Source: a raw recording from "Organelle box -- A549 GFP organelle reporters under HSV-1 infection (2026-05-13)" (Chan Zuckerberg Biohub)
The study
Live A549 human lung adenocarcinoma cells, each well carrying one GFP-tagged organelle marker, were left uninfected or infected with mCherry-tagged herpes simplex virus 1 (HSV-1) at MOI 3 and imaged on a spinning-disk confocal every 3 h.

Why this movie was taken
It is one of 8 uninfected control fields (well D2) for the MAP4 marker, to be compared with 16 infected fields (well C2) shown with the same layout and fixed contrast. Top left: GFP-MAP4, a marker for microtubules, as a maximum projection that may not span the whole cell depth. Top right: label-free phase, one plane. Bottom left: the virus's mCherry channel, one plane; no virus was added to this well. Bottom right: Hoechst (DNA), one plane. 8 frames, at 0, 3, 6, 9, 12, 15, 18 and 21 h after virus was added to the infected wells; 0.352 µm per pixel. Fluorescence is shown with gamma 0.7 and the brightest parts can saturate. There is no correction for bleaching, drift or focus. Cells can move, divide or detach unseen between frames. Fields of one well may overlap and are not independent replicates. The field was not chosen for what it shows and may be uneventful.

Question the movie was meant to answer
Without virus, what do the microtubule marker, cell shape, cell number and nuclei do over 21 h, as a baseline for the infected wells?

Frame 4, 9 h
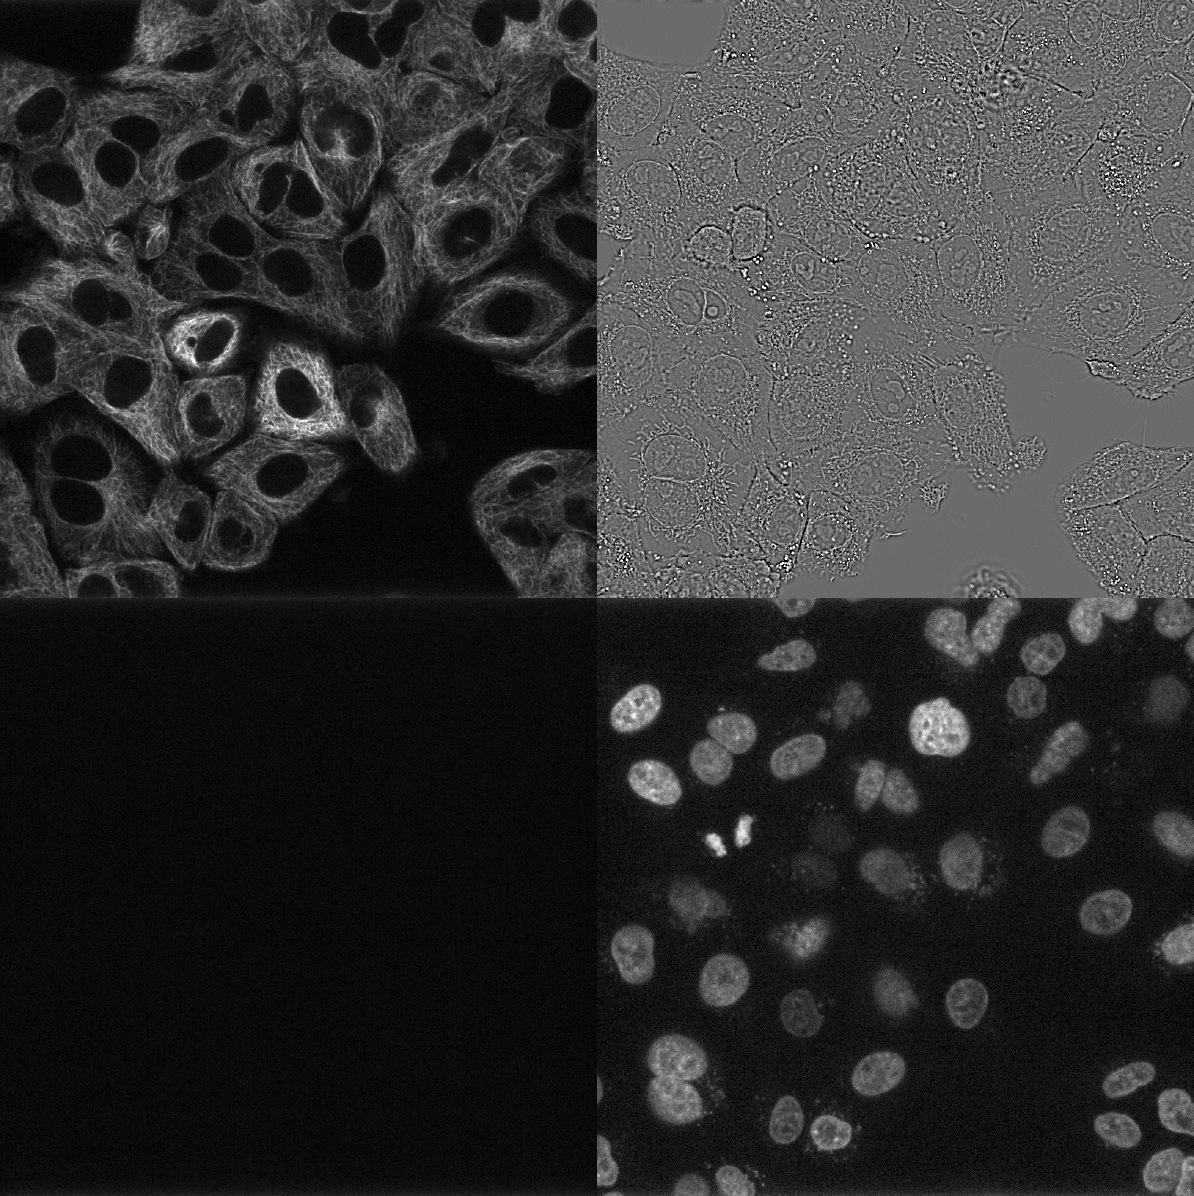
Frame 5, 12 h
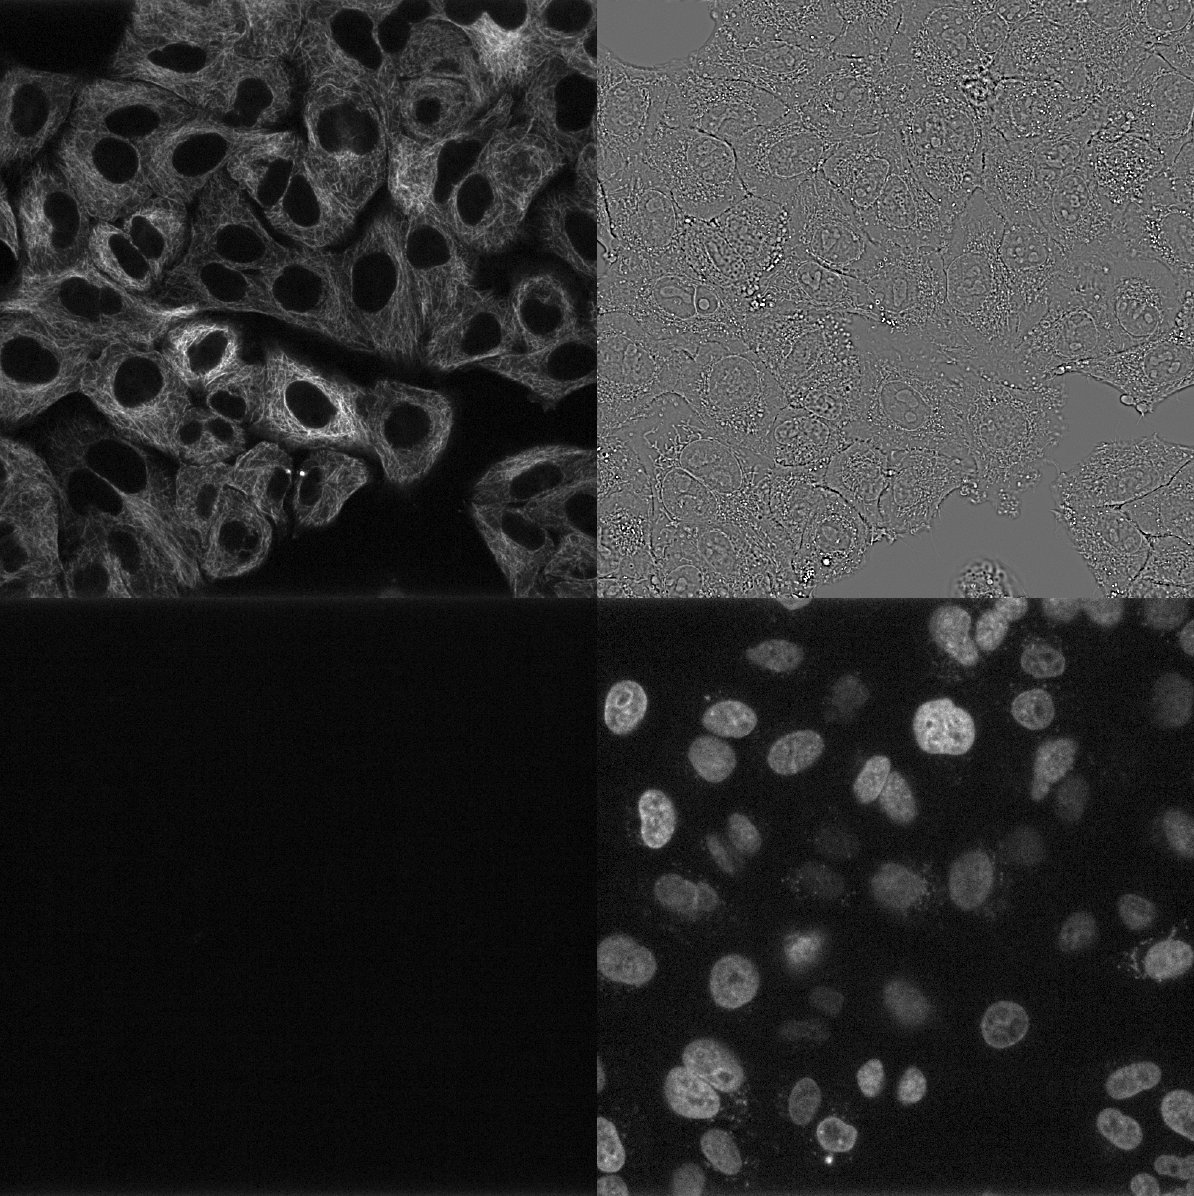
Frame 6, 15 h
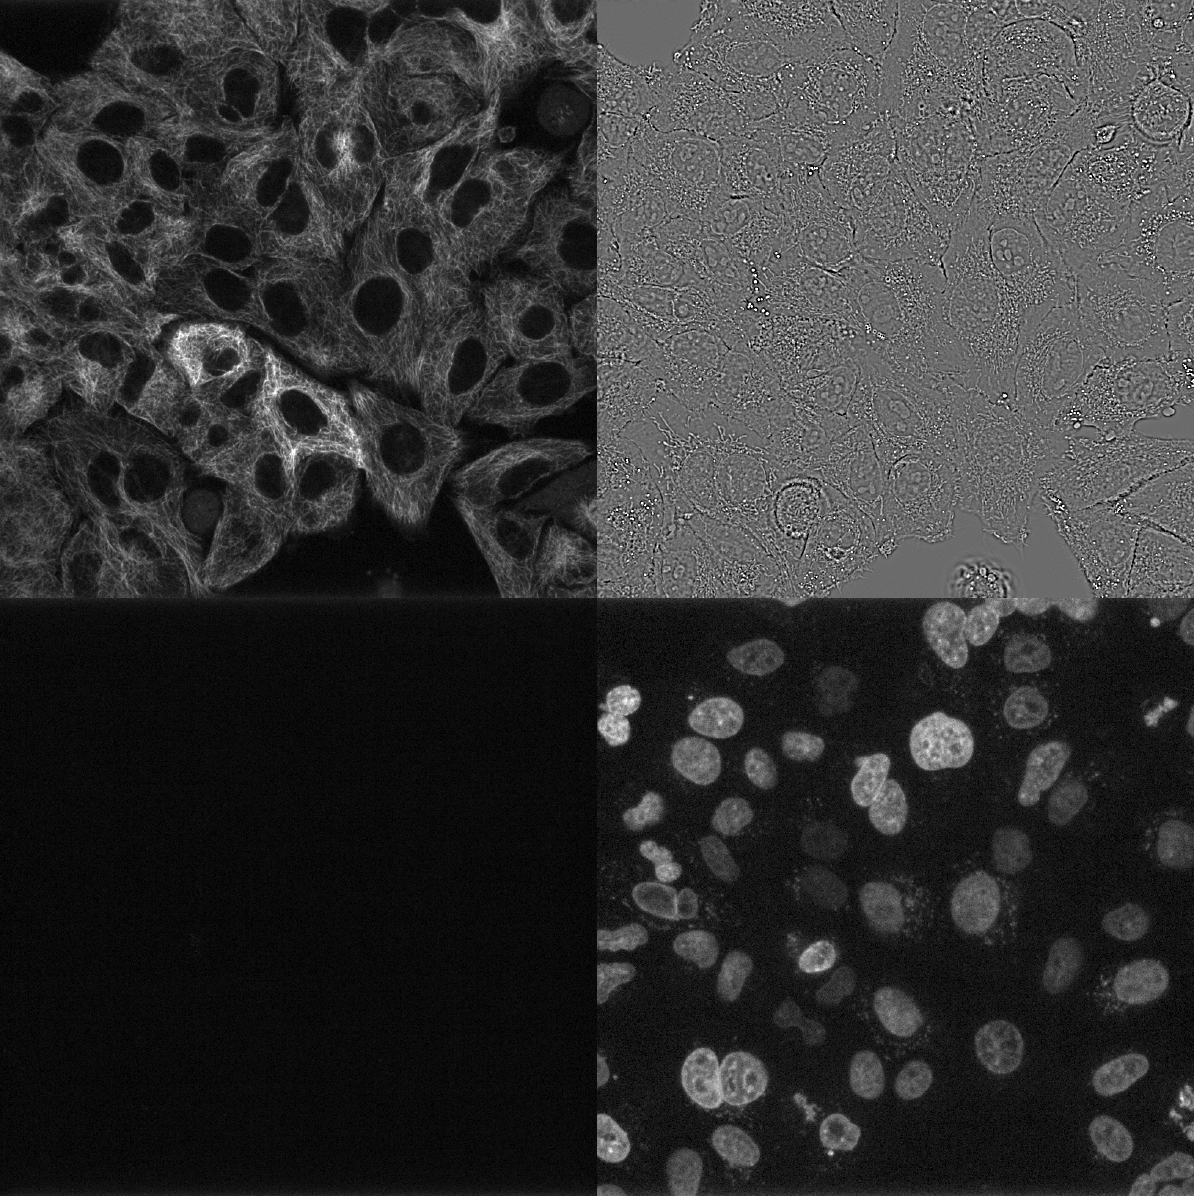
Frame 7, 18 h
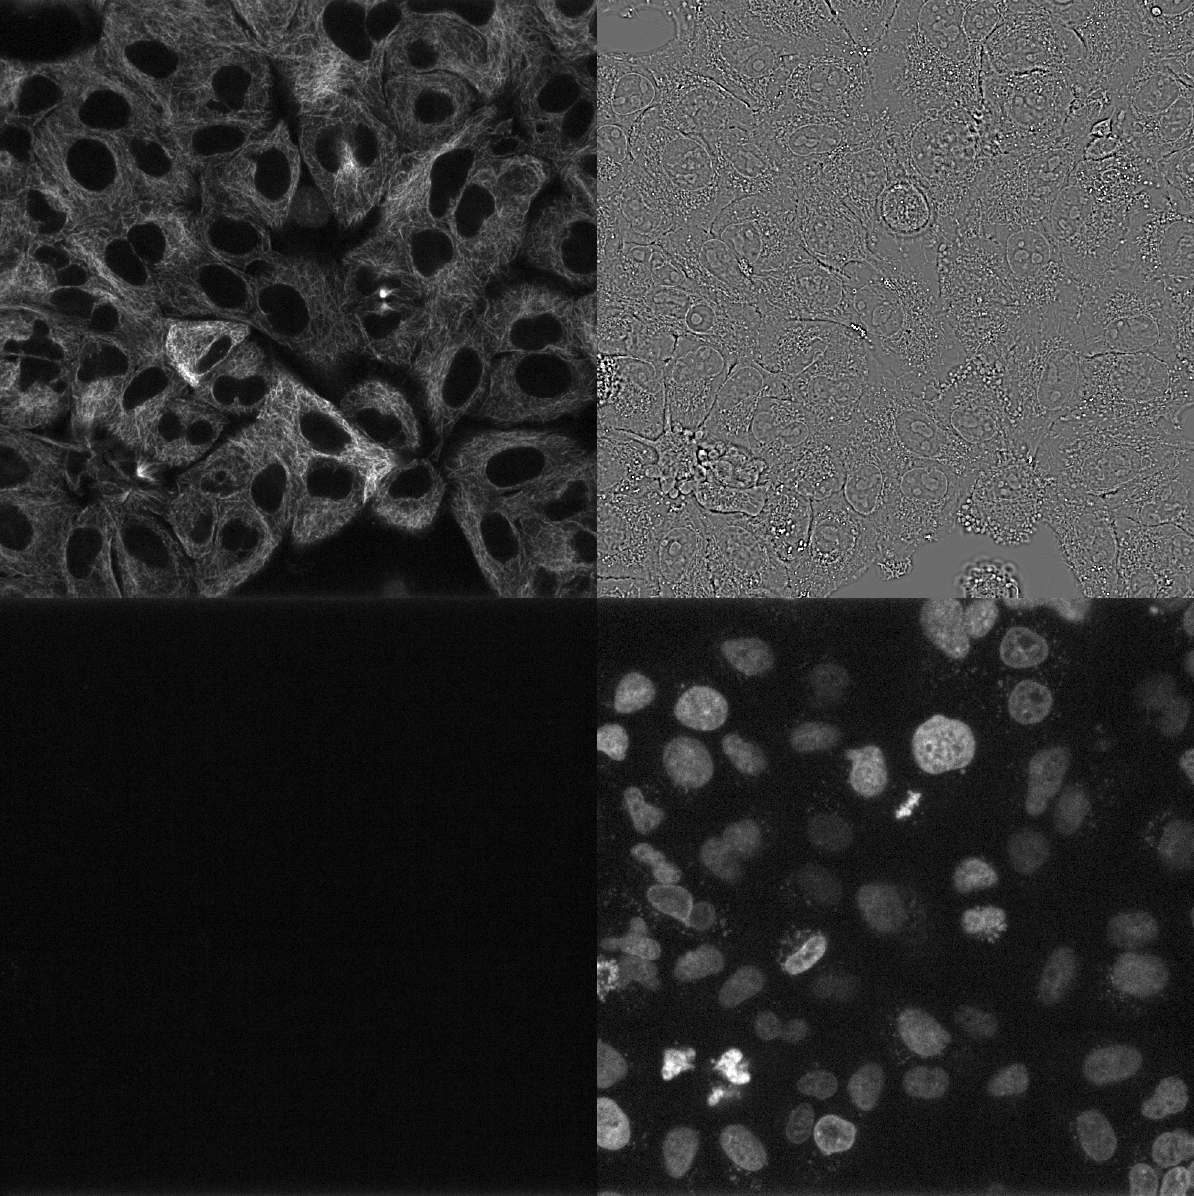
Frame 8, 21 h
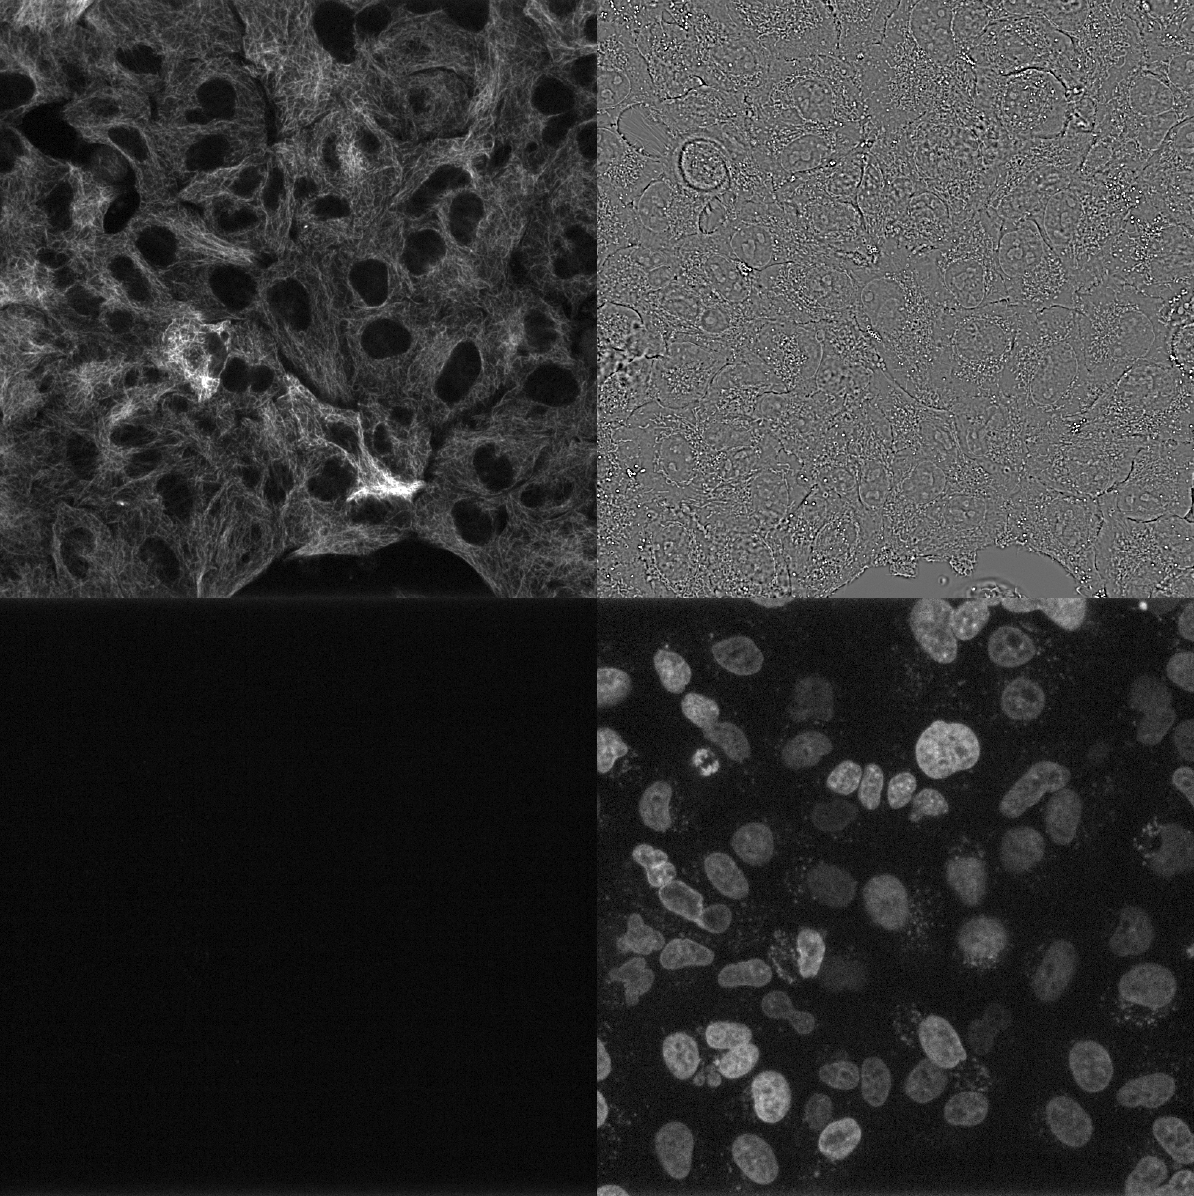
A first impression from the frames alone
A dumbbell-shaped nucleus persists for at least 6 h after one dim nucleus is replaced by two bodies. Frames show one dim oval at 9 h, two dim bodies at 12 h, and a two-lobed shape with a narrow waist at 15, 18 and 21 h. Normal sister nuclei nearby separate and round up within 3-6 h. Inference: the sisters may be joined by a chromatin bridge, or cytokinesis may have failed and left one constricted nucleus. Bright MAP4 bundles next to it might instead pinch an undivided nucleus. Notes treated the pair only as a possible division and did not follow the lasting connection.

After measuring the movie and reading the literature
One daughter nucleus stays dumbbell-shaped after apparent division
In an uninfected lung cancer cell culture, one nucleus was apparently replaced by two separate daughters, and one daughter by itself (not the joined pair) kept a waisted dumbbell shape in all four remaining frames, at least nine hours; most daughters of other divisions in the same well looked oval.

The dumbbell is real in the imaged plane, but it is not what the first reader took it to be. What cannot be tested comes first: Hoechst is a single plane, there is no lamin or membrane marker, and the division fell between frames.

From 0 to 9 h one dim nucleus grows from 165 to 202 µm². At 12 h two dim bodies of 93 and 115 µm² lie in its place, with no other dim nucleus nearby at 9 h. Division is therefore inferred. The first reader treated these bodies as the future lobes. Tracking shows that the lower body is already waisted at 12 h and alone becomes the dumbbell, in 4 of 4 frames to 21 h. The upper body stays a separate nucleus. Hoechst falls to background between the two bodies (23 and 18) but stays at 34-47 through the waist. The waist is 4-6 µm wide, and low solidity (0.76-0.87) holds at every threshold tried. A normal sister pair has an empty gap and solidity 0.96-0.98 at 12-18 h. Neither a bridge joining the sisters nor failed cytokinesis fits.

The best reading is one daughter nucleus that was lobed within 3 h of division and stayed so for at least 9 h. This is one clear event. The upper sister may be two-lobed at 18 h but is out of focus. In D2_2 a sister from a clear division becomes kidney-shaped and mildly waisted (solidity 0.88-0.94), weaker than the target; D2_5 has a clear dumbbell of unseen origin. Most of about 16 other divisions found in four uninfected movies gave oval or bean-shaped daughters. That search missed both known lobed cases, so it yields no frequency. All fields come from one well.

The cause is untested. Curving around a spindle pole would put the concavity away from the sister. It lies there at 12 and 15 h, but faces the sister at 18 and 21 h. MAP4 lies across the mid-axis in 4 of 4 frames, so microtubules may hold the waist, but the projection could place them above or below it. A folded nucleus cut by one plane is also possible.

The record has no paper and does not mention this. Nuclei misshapen from mitotic exit are known after Aurora A loss (PMC12669695) and YB-1 knockdown (PMC4350100), and lobulated nuclei are known in cancer cells. What is left is a spontaneous example in A549. Its use is as a caution: lobed nuclei belong to the uninfected baseline and can be miscounted as two nuclei or as a virus effect.

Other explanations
1) Chromatin bridge between sisters (first reader), about 3%: the gap between the sisters is at background in 2 of 2 frames measured, and the waist is 4-6 µm wide. 
2) Cytokinesis failure leaving one constricted nucleus, about 4%: two bodies in two MAP4 territories. 
3) One binucleate daughter, or touching or overlapping nuclei, about 8%: a smooth filled waist in 4 frames and a single phase outline at 18 h argue against; no lamin stain. 
4) One-plane view of a curved or folded single nucleus, about 10%: still one daughter nucleus, but not a true dumbbell in 3D. For: single plane and a neighbour of low focus. Against: MAP4 projection also shows two separate holes at 12, 15 and 18 h. 
The next two concern cause and overlap with the best reading. 
5) Abnormal (for example multipolar) mitosis: not seen and DNA per lobe not measurable; about 10-15%. 
6) Microtubules pinching the nucleus: MAP4 at mid-axis exceeds the lobe minima in 4 of 4 frames (84, 73, 42, 66 against 15-29), which favours it, but MAP4 may lie above or below. Onset by the first frame after division limits it to very early interphase or to maintenance; about 15-20%. Pinching by the bright-MAP4 cells is unlikely: they are neighbouring cells.

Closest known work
Nearest: PMC12669695 (passages opened). Same: nuclei misshapen from mitotic exit, with chromosome sets bent around spindle poles. Differs: HeLa with Aurora A inhibited or depleted, poles labelled. PMC4350100 (passages opened). Same: post-mitotic lobed nuclei with microtubules implicated; it notes lobulated nuclei in cancer cells. Differs: YB-1 knockdown in HeLa. PMC13672370 (passages opened): microtubule-driven deformation after mitotic slippage, not after cytokinesis failure; induced tetraploidy. PMC13761373 (passages opened): blebs form within about 12 h of mitosis and may last to the next; small blebs in mouse fibroblasts. Abstracts only: PMC7072206, PMC11647624, PMC12528419. Left as new: only a spontaneous, time-resolved example in untreated A549; no new mechanism.

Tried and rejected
Scan for waisted nuclei: 13, 6, 12, 9 candidate frames in D2_8, D2_5, D2_2, D2_7 and 17, 43 in infected C2_0, C2_12. It caught the target at 15, 18 and 21 h but missed 12 h, and also catches touching and damaged nuclei, so not used as a frequency. Scan for sister pairs: missed both known lobed cases. Upper-body masks at 15 and 21 h merged with neighbours and were discarded. Concavity direction: mixed. D2_5: its dumbbell is followed at 18 h by two small nuclei and at 21 h by a three-lobed and an oval one; in D2_2 another bilobed nucleus at 12 h is followed by two nuclei at 15 h. Division or separation of lobes cannot be told apart, so neither was used. The second would weaken the single-nucleus reading for those cells.

